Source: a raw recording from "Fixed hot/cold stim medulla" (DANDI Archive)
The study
The authors image neurons of live larval zebrafish by two-photon microscopy while the water flowing past is warmed and cooled, to ask how medulla neurons represent hot and cold. Optical planes through the hindbrain were recorded one after another, each during its own run of the same temperature sequence.

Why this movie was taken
It is one plane (index 15) of that series, from fish 94, 5 days post fertilisation, nac -/-; Elavl3-H2B:GCaMP6s. The indicator is in neuronal nuclei: each small spot is a nucleus, brighter when its neuron is active. One grey panel, aimed at the medulla; neighbouring regions may be included, and the picture may be rotated or mirrored. It covers 0-1068 s in 171 frames, each a 6.3 s average, so faster events are blurred; pixels 0.893 µm. Smoothed, fixed contrast, no motion or bleaching correction; speckle is photon noise and focus can drift. Approximate water temperature: 24.7 °C at start; cooling 29-81 s to 19.0; warming in steps 81-228 s to 33.5, with a dip at 163-197 s; near 32 until 318 s; cooling to 18.7 by 420 s; warming 501-546 s to 24.7 and 630-666 s to 31.8; cooling 736-811 s to 25.4 and 872-926 s to 18.7; warming 972-1009 s to 27.8; 25.2 at 1053 s; 28.2 at end.

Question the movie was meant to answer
Does nuclear fluorescence in this plane change with water temperature, and if so where, when and in which direction?

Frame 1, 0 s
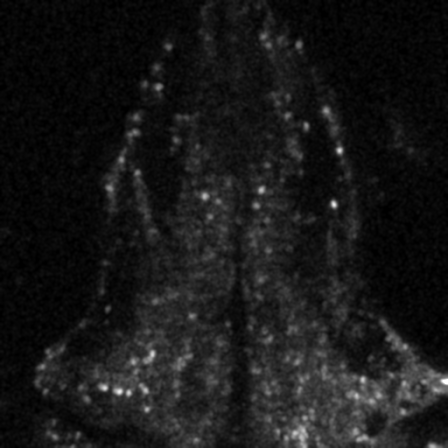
This is the hindbrain of a 5-day zebrafish larva, in which neurons carry GCaMP6s on histone H2B, so each spot is a nucleus reporting slow, calcium-linked activity. Two halves flank a dark midline. The narrow end is probably caudal medulla and the broad end rostral hindbrain, perhaps near the cerebellum. The dark strips between the nucleus-rich core and the thin lateral rows of nuclei are probably neuropil, where axons and dendrites lie but the nuclear label is absent. The sides do not match exactly, so the plane may be slightly tilted.

In other larval zebrafish work, heat-sensitive trigeminal neurons carry skin temperature into the hindbrain, where cells rise with warming or with cooling, some tracking temperature level and others its change. The experiment asks whether neurons in this plane do so as the water is cooled and warmed.

The water is now at 24.7 °C, before the first cooling. Most nuclei are dim, while scattered bright ones lie near the midline, along the lateral rows and in clusters at the broad end. These may be spontaneously active or simply rich in indicator; a single frame cannot separate the two, so it serves as the baseline for later changes.

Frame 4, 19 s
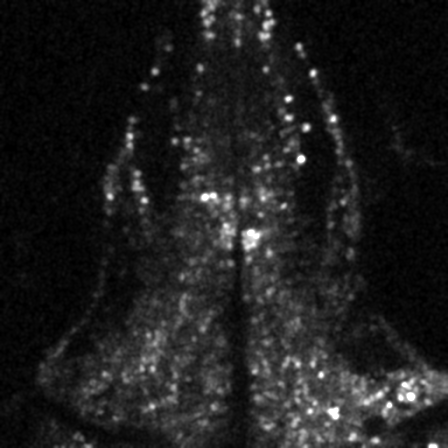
Many hindbrain neurons become active together between 13 and 19 s, while the water is still near 24.7 °C. Cooling begins only at about 29 s, so this burst is unlikely to be a response to the temperature sequence. Paired clusters flanking the midline, faint at 13 s, light up together, more strongly on one side. Nuclei on both sides of the narrow end, along the inner and lateral rows and in the broad end brighten too.

Such broad, bilateral recruitment would fit a spontaneous swim attempt or arousal event, which in other larval zebrafish recordings engages hindbrain motor networks, but no tail record here confirms it. The paired clusters were already faintly visible in place, favouring a calcium rise there, although a movement-related focus shift could add to the change elsewhere.

By contrast, a lateral cluster at the broad end appears by 6 s and persists. Because different nuclei enter the plane early on, the 0 s frame is a weaker baseline than I suggested.

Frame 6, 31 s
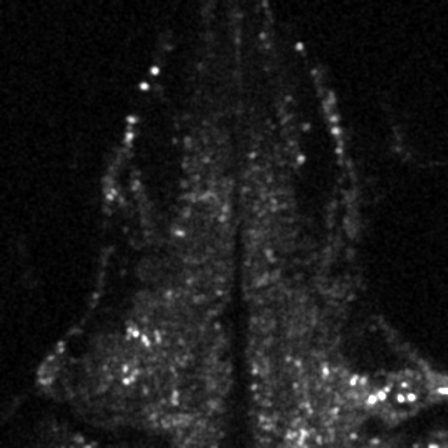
The synchronous burst is ending, while a smaller, different set of neurons is brightening. The paired midline clusters lose about half their gain by 25 s and are lost among their neighbours by 31 s, and the caudal groups at the narrow end fade steeply over the same interval. This probably reflects calcium falling after a brief bout of firing, filtered through the indicator's own decay; a nuclear-targeted GCaMP3 takes about 2 s to halve after a short train of spikes (PMC4244806), so nuclear clearance can keep pace with this fall. The pattern of nuclei changes near the midline, but the lateral rows keep theirs and the tissue barely slides, so any focus shift is probably small.

Uniform dimming cannot explain everything: two nuclei in one lateral row, a group in the broad end on that side and a single nucleus in the core brighten as the burst fades. Their rise is already visible at 25 s, before cooling starts at about 29 s, so it cannot have begun as a cold response. Cooling has barely started by 31 s; whether these cells stay bright through the ramp to 19 °C will be the first useful test.

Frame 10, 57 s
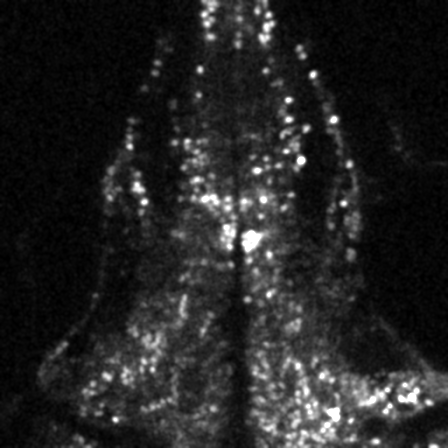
Two things happen together as the water cools: rostral hindbrain neurons brighten progressively along the ramp, and a second burst recruits the caudal and midline network seen at 19 s. On the side of the stronger cluster the rostral signal climbs from 38 s and is about 60% above its 31 s level by 57 s, well beyond its brief rise at 19 s. A rise that follows the ramp is what cold-activated input would give, although slower calcium clearance in the cold could add to it; in other larvae, gradual cooling to 11 °C, much colder than here, raises hindbrain calcium (PMC8996001).

The paired midline clusters reappear by 38 s, change little to 44 s, strengthen at 50 s and brighten steeply by 57 s with the caudal groups. Because they were already in place, and the lateral rows keep their pattern, the jump probably reflects calcium entry during synchronous firing, perhaps a swim attempt. Cooling may have promoted it, but the similar burst before any cooling means these cells are not shown to be cold-coding.

The lateral-row and core nuclei that brightened before cooling fail the test I set: they fade as the water cools.

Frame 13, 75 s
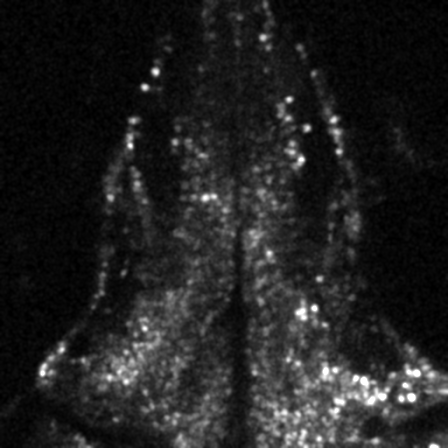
The midline and caudal burst collapses while the water is still cooling toward 19 °C, but rostral hindbrain neurons keep much of their rise. The paired midline clusters peak at 63 s, weaken by 69 s and nearly vanish by 75 s, and the caudal groups follow, so this is a transient bout rather than a sustained cold drive. The rostral signal on the stronger cluster's side also peaks near 63 s but at 75 s is still about 40% above its level at the start of cooling, which fits a cooling response that outlasts the bout.

Individual nuclei brighten as the clusters fade. A single nucleus beside the lateral neuropil, inconspicuous at 31 s, rises from about 63 s and roughly triples by 75 s, while the granular patch next to it hardly changes; a calcium rise is the simplest reading. A compact rostral group on that side is bright by 69 s, and two nuclei in the opposite lateral row by 75 s. All could be cold- or cooling-activated. Some fine texture and the midline outline change too, so a modest shift in depth may have selected some of them. Return at later coolings in the same place will be needed to assign temperature coding.

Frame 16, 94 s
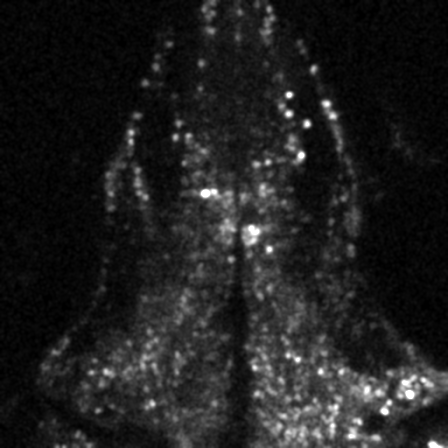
The caudal and midline hindbrain network is recruited a third time, now as the water begins to warm from its coldest point. The paired midline clusters are inconspicuous at 82 s, brighten by 88 s and strengthen by 94 s, again more on one side, while the caudal groups return on both sides. With bursts before cooling, during cooling and now early in warming, their onsets roughly 35 s apart, this network does not follow one temperature or direction. A recurring internal rhythm or swim attempts could drive it.

The cells that brightened late in the cooling do the opposite. The nucleus beside the lateral neuropil is brightest at 82 s, just as cooling stops, and has lost most of its gain by 94 s; the compact rostral group is already fainter at 82 s and lost by 88 s, and the two opposite lateral-row nuclei fade by 94 s. Such timing fits neurons driven by falling temperature rather than by cold itself, though one cycle cannot exclude spontaneous firing. The tissue also slides about 2 µm caudally as warming begins, so a depth change may add to the exchange.

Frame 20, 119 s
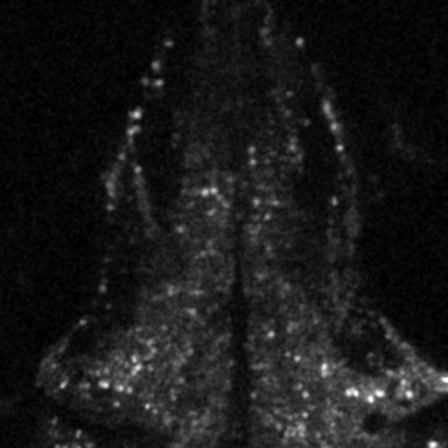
The caudal and midline hindbrain nuclei hold their raised signal through 107 s, then lose it abruptly just as warming stops and the water settles near 24.9 °C. The paired midline clusters lose most of their gain by 113 s and merge with their neighbours by 119 s, along with the caudal groups and much of the rostral hindbrain on the brighter side. They fell during cooling in the previous cycle, so neither a steady warm nor a steady cold response fits.

Calcium clearance probably contributes, because the clusters have dimmed in place by 113 s while the lateral rows still look much the same. By 119 s the plane itself has changed: the border around the lateral neuropil sharpens, the lateral-row pattern alters and a short rostral row stays bright. A shift in depth therefore probably completes the loss, so the cells may not be as silent as they appear at 119 s. This cycle lasts about 26 s, much longer than the first burst, which makes a fixed rhythm less certain. Only the neuropil nucleus and the rostral rise have so far followed cooling.

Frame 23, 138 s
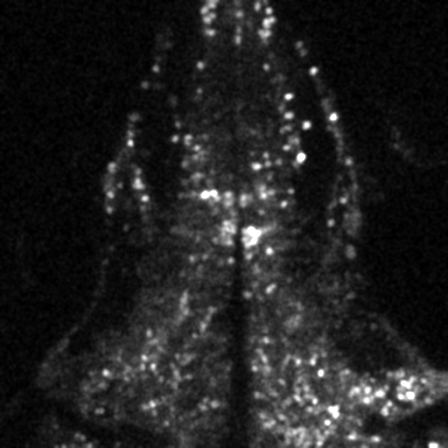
The caudal and midline hindbrain nuclei return for a fourth time, now while the water is held near 24.9 °C between warming steps. The paired midline clusters and caudal groups are absent or faint through 126 s, appear together at 132 s and brighten strongly by 138 s, the clusters again more on one side. Onsets now fall about 35-47 s apart: before cooling, during cooling, early in warming and at a steady temperature. A burst that begins without any temperature change points to an internally generated process, perhaps repeated swim attempts or arousal, rather than a thermal response.

Some of the return is probably refocusing, because the plane had shifted by 119 s: elongated structures emerge in the rostral hindbrain while the lateral neuropil border and several lateral-row nuclei fade. But between 132 and 138 s the clusters brighten largely in place, and a pair of core nuclei, visible throughout, intensifies too, so a calcium rise is probably added.

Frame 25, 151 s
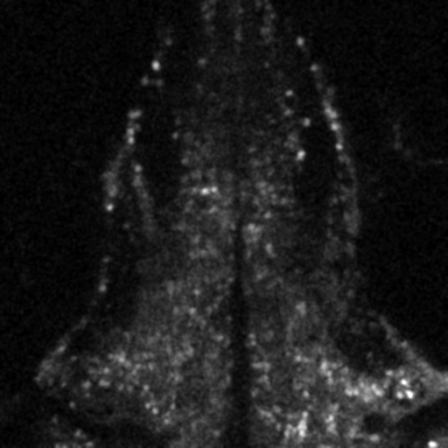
The fourth cycle ends while the water is on its warming ramp toward 30 °C and before the dip at 163 s, so the fall cannot be blamed on cooling. The caudal groups and paired midline clusters dim only partly by 144 s, then drop steeply by 151 s, leaving a faint remnant of the stronger cluster.

The drop is not too fast for nuclear clearance: a nuclear-targeted GCaMP3 halves in about 2 s after a short train (PMC4244806), so firing that stopped after 144 s could give this loss within one step. Tissue movement probably adds to it, because the elongated rostral structures disappear, a few lateral-row nuclei become visible or brighten, and the whole hindbrain slides about 2 µm caudally.

The bright core pair and one nucleus beside the core remain recognisable but dimmer. Their calcium may be falling, perhaps with warming, or they may sit partly out of focus. Because they survive the shift, they are better candidates for following temperature than the clusters, though neither yet shows a temperature response.

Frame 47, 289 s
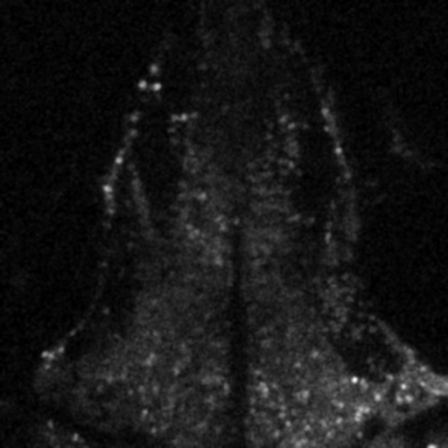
The hindbrain falls to its lowest activity so far as the water becomes hot, and from about 245 s it stays there in a steadier plane. The bright core pair fades by 163 s, during the warming to 30 °C, recovers only slightly in the dip and stays dim on the hot plateau, so it behaves like cells silenced by heat, or simply released from cooler drive, rather than heat-activated cells.

Warming brings brief events instead. Nuclei at the lateral corner of the broad end are bright through the dip and gone by 214 s. As the water climbs past 32 °C, nuclei along the neighbouring border flare at 214-226 s, and at 220 s the caudal groups, clusters and lateral rows brighten faintly for a single step. The border cells may signal rising temperature, and the short rise may be a startle or swim attempt, but nuclear texture changes with the tissue's slide, so refocusing could produce both.

On the plateau, a ring of nuclei beside the lateral neuropil, bright by 245 s, dims between 264 and 289 s while the adjacent granular patch stays unchanged, probably reflecting falling calcium: adaptation to heat, or spontaneous activity ending.

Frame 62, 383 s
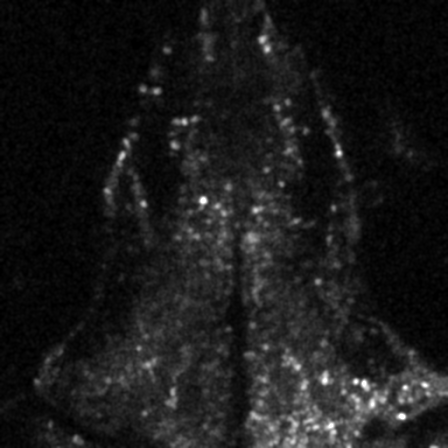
Hindbrain neurons brighten progressively as the water cools from the hot plateau, repeating on a slower ramp the rise of the first cooling. A core nucleus in the place of the earlier bright pair begins to climb within seconds of the ramp's start near 318 s and more than doubles by 383 s. The midline follows from about 327 s; rostral nuclei on the already brighter side join from about 358 s, and caudal and inner-row nuclei on both sides mainly in the last step. The long, smooth rise favours cold-activated input or release from heat-driven inhibition over spontaneous firing.

The nucleus beside the lateral neuropil that brightened in the first cooling returns in the same place: it rises from about 333 s, is roughly four times its plateau level at 358-364 s, and is already declining by 383 s although the water is still cooling. It probably responds to falling temperature and adapts.

Movement still contributes: the tissue slides about 2 µm rostrally by 345 s, and elongated rostral structures and a patch beside the midline emerge by 383 s. Persistence to 420 s and repetition in later coolings are the tests.

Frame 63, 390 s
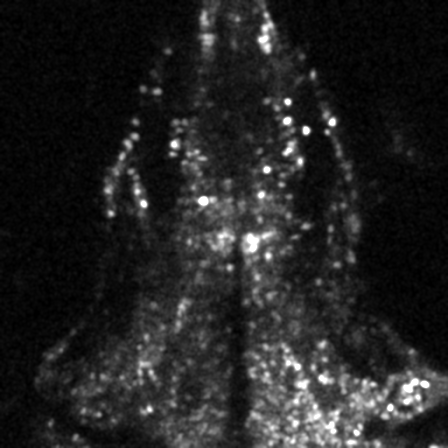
The hindbrain switches into its recurrent bright state in a single 6 s step, still partway down the cooling ramp and after no sustained widespread rise late in the hot plateau. The paired midline clusters return, again stronger on one side, with the caudal groups, inner-row nuclei and much of the rostral hindbrain on the brighter side. The midline patch emerging at 383 s was the stronger cluster reappearing, so part of the gradual rise I tied to cooling was probably the start of this cycle.

Cooling may promote it, through cold-driven input or a swim attempt, but the same pattern came before any cooling and during warming. Movement contributes again: a row of three inner nuclei dims, the brightest nucleus in one lateral row is replaced by another, and elongated rostral structures change position.

The bright core nucleus stays in place and bright, as do a few inner-row nuclei that intensify where they were already visible. For these, a real calcium rise remains plausible; outlasting this cycle to 420 s would support cold coding.

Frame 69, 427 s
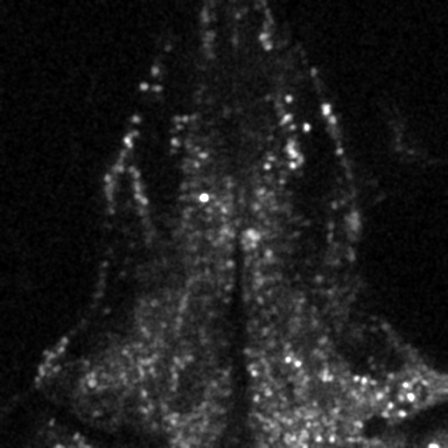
The caudal and midline hindbrain nuclei lose much of their bright state, regain it and lose much of it again while the water finishes cooling, whereas the rostral hindbrain dips far less and then begins to relax. At 402 s the caudal groups lose about half their signal and the paired midline clusters about 40%, while the rostral signal on the brighter side falls by less than a tenth; all recover by 408-415 s and the clusters weaken again by 421-427 s. The lateral rows keep their pattern through these steps, so depth movement is probably not the main cause. Two bouts of network firing superimposed on a steadier cold-related rise fit better, since nuclear indicator can clear within a few seconds.

The bright core nucleus passes the test I set: it stays bright in both phases, past 420 s. Two adjacent rostral nuclei do too. Their calcium is probably still high, consistent with cold-activated firing, although steady spontaneous firing remains possible. The nucleus beside the neuropil behaves differently: it is still above its resting level at 427 s but has lost about half its peak gain, more like a cell driven by cooling than by cold. Dimming of the core nucleus during the next warming, from 501 s, would strengthen its case.

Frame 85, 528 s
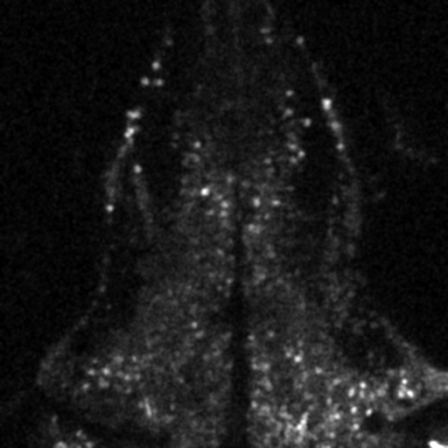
The midline and inner-row hindbrain neurons hold a raised signal through most of the cold plateau, then lose it within about 27 s of warming starting at 501 s. Both midline clusters strengthen by 446 s, again more on one side, and stay bright through 502-509 s with many nuclei recognisable in place. This is much longer than the earlier cycles. Cold-driven input or tonic motor activity could sustain such calcium, and slower calcium removal in cold cells could help.

The core nucleus stays bright in the cold and is dimmer by 528 s, as I predicted for a cold-coding cell. The clusters fall with it: about two thirds of their drop has happened by 521 s, while the lateral pattern is still steady, so lost drive is probably the larger part. By 528 s the tissue has slid about 2 µm caudally and rostral nuclei look streaked, so a depth shift, perhaps caused by warming itself, completes the change. The lateral rows keep several bright nuclei, which rules out uniform dimming.

Within the plateau, inner-row and caudal nuclei slowly dim while a core nucleus opposite sharpens, probably adaptation or slow drift; the nucleus beside the neuropil returns to rest, as expected if it signals cooling. A repeat in the 872-926 s cooling is now the key test.

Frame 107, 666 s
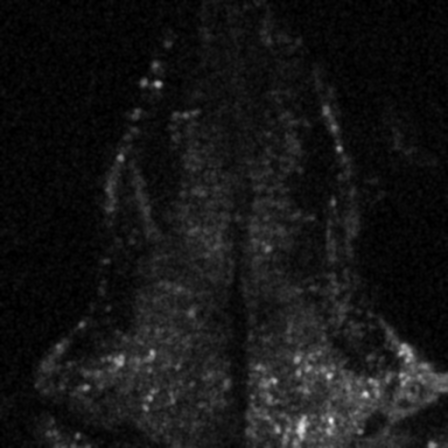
Core and inner-row hindbrain neurons fall further from their cold-plateau brightness, and no strong paired-cluster burst appears in the sampled frames, either at 24.7 °C or during the second warming from 630 s. The inner-row nuclei nearer the caudal end are mostly lost by 553 s. The brightest core nucleus left at 528 s fades more slowly in place, is faint by 597-622 s and cannot be picked out by 641 s. Its gradual loss fits calcium falling as cold drive ends, although slow focus drift could look the same.

The second warming brings a faster exchange in the rostral hindbrain. The lateral-corner nuclei, bright through 622 s, fade by 641 s, while nuclei on the neighbouring border and a group nearer the midline brighten by 666 s. The corner-to-border switch resembles the one at 195-220 s, so opposite cool and warm responses become more plausible. However, a row of three inner nuclei emerges from 622-641 s and the rostral texture changes, so heating may instead shift the tissue repeatably in depth. The next cooling, from 736 s, should reverse either process, so only cells that stay in focus can separate them.

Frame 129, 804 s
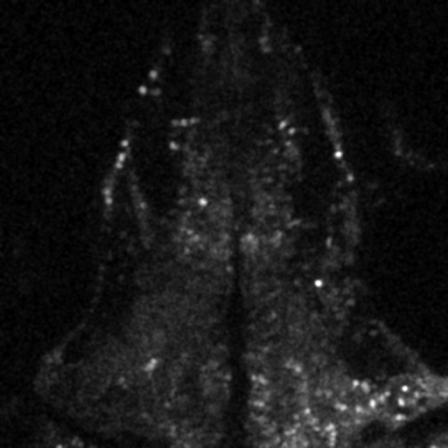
Cooling from the hot plateau recruits individual hindbrain neurons gradually. The core nucleus and an inner-row pair nearer the caudal end brighten by 760 s, about 24 s into the ramp; the stronger midline cluster follows by 779-804 s. On the stronger cluster's side, the nucleus beside the neuropil that brightened in the two deep coolings rises again in the same place: weak at 779 s, it reaches about six times its hot-plateau level by 798-804 s, while the granular patch next to it barely changes. A third recurrence makes spontaneous firing unlikely and favours input driven by falling temperature, here at 26 °C and warmer, so deep cold is not needed. The row of three inner nuclei stays visible, but a slide of about 3 µm rostrally means small depth changes may contribute.

In one lateral row, one of two adjacent nuclei dims with cooling while its neighbour stays bright, making it a warm-cell candidate.

The corner-to-border exchange I expected cooling to reverse had already reversed by 691-710 s, in steady heat. The border cells may signal warming transiently, but the corner cells' return cannot be a cooling response.

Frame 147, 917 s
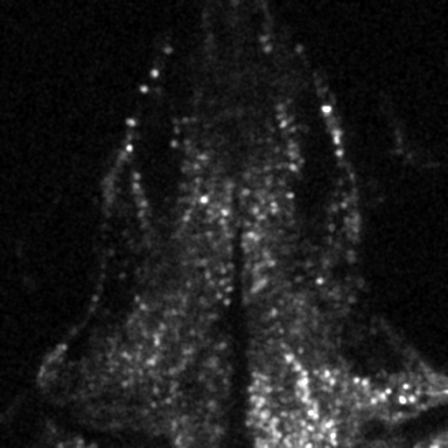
Hindbrain neurons brighten in a rising wave during the 872-926 s cooling, after fading while the water stayed near 25 °C. The rise is faint at 880 s, clear by 898 s and stronger at 917 s in rostral, midline and inner-row nuclei, mostly on the usual brighter side, where the rostral signal is then about 70% above its level in the hold. This repeats the broad rise of both earlier deep coolings, supporting cold-activated input or cold-evoked motor activity. Depth movement also recurs: the dark midline extends caudally, the row of three inner nuclei breaks up, and different lateral-row nuclei appear.

The nucleus beside the neuropil is the clearest single cell. Very bright at 804 s, it loses most of its gain by 823 s, soon after cooling stops, with little change in neighbouring texture; it climbs again from about 892 s and is bright at 911-917 s in the same place. This is its fourth rise with a cooling ramp, so it probably signals falling temperature rather than cold. A neighbour that brightens around 861 s shows that firing, or focus, can also change at steady temperature.

The bright core nucleus persists through the 25 °C hold, so it does not simply signal deep cold.

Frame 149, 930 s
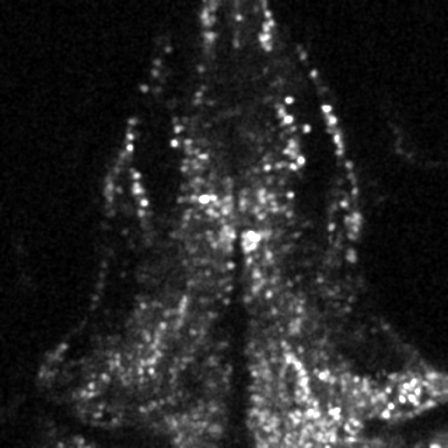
The hindbrain re-enters its recurrent bright state as the water reaches its coldest point, turning the gradual rise seen by 917 s into a fast one. The paired midline clusters and the caudal groups on both sides jump by 924 s and strengthen again by 930 s, the clusters once more on the usual side. Deep cooling has now been accompanied by this state three times. Cold-driven input or a cold-evoked swim attempt could promote it, but its earlier appearances before cooling, early in warming and at a steady 25 °C show that cold is not required.

Several inner-row nuclei and the core nucleus brighten where they were already visible, a nucleus beside the core one joins at 930 s, and the jump comes without an abrupt change in the lateral rows' pattern, so a real calcium rise is likely. Depth movement may still contribute: elongated rostral structures emerge on the opposite side, and some lateral-row nuclei dim.

The nucleus beside the neuropil goes the other way. It peaks at 917 s and has lost about half its gain by 930 s, while its neighbours brighten. Its fall starts within seconds of the end of cooling, so it still fits a cell that responds to falling temperature.

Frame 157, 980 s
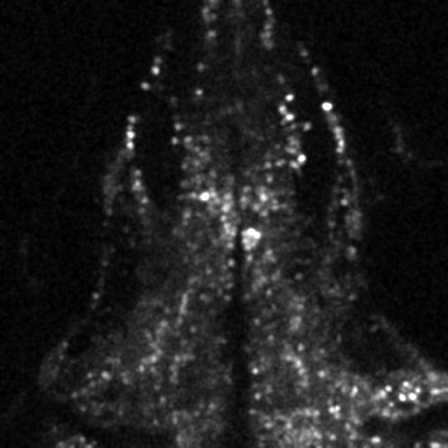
The hindbrain relaxes from its 930 s peak while the water stays near 18.7 °C, but part of the network holds its signal. Rostral nuclei, the caudal groups and one short lateral row dim gradually, much of it by 955-961 s. Warming starts only at about 972 s, so it cannot have caused this loss. Adaptation of cold-driven firing, or slow calcium clearance after a bout near 930 s, is probably part of the explanation.

The stronger midline cluster and the bright core nucleus stay bright in place to 980 s, whereas the neighbour that joined the core nucleus at 930 s fades by about 949 s. This split fits brief and sustained responses to cold, as on the earlier plateau, although tonic activity unrelated to temperature remains possible. A slight caudal slide and the fragmentation of an elongated rostral structure suggest that depth drift adds to the dimming.

Warming is only about 8 s old and has produced no abrupt collapse. If the sustained cells depend on cold, they should fall by about 1009 s.

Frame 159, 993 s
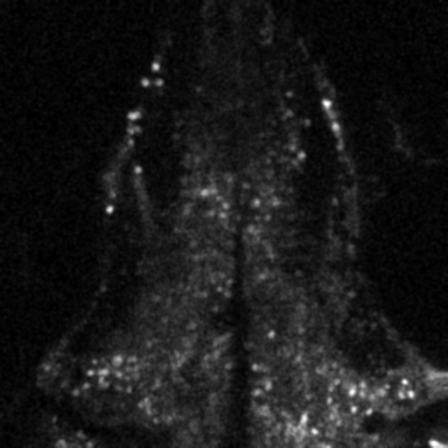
The midline, inner-row and caudal hindbrain nuclei lose their sustained signal within about 21 s of warming onset, as I predicted for cold-dependent cells. The stronger midline cluster and core nucleus dim by 986 s; by 993 s the cluster is a faint patch and the core nucleus a weak remnant, while the caudal groups almost vanish. This repeats the collapse at 501-528 s, so loss of cold-driven input, or inhibition recruited by warming, could contribute.

The repeat does not settle the question, because the tissue again slides caudally and the elongated rostral structures disappear. So steep a drop across many cells is probably partly defocus, with warming itself perhaps shifting the tissue in depth.

On the side opposite the stronger cluster, a lateral-row nucleus and a rostral group brighten by 986 s and persist at 993 s. They rule out uniform dimming and are warming-response candidates, although the same shift could have brought them into focus.

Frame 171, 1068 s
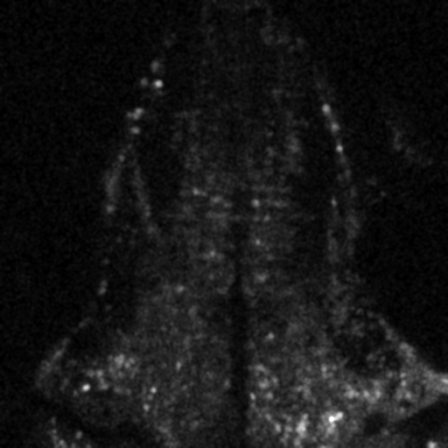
The midline and inner-row hindbrain neurons stay near baseline as mild warming gives way to cooling to about 25 °C and a final rewarming. The paired clusters do not return. This fits cells that need deeper cold, although the focal plane never clearly returns to its cold-plateau position either.

The opposite lateral-row nucleus weakens my warming-response reading at 993 s: it dims by 1005 s, before warming ends, and is nearly lost by 1018 s.

In the rostral hindbrain, lateral nuclei on the brighter side fade by 1018-1030 s near the warm peak, return in similar positions by 1043-1055 s as the water cools, and fade again by 1068 s with rewarming. They could be inhibited by warmth or driven by cooling. However, an elongated pair nearby appears and disappears with them, and the neuropil border changes too, so temperature-linked movement in depth may produce the same alternation. The nucleus beside the neuropil, which rose with the four larger coolings, shows no comparable rise in this shallow, brief one.

Overall, fluorescence here does change with temperature, most broadly upward in deep cold and in all three deep coolings. Focus shifts and spontaneous activity limit what can be said of most single cells; the neuropil nucleus is the best case, rising with falling temperature.

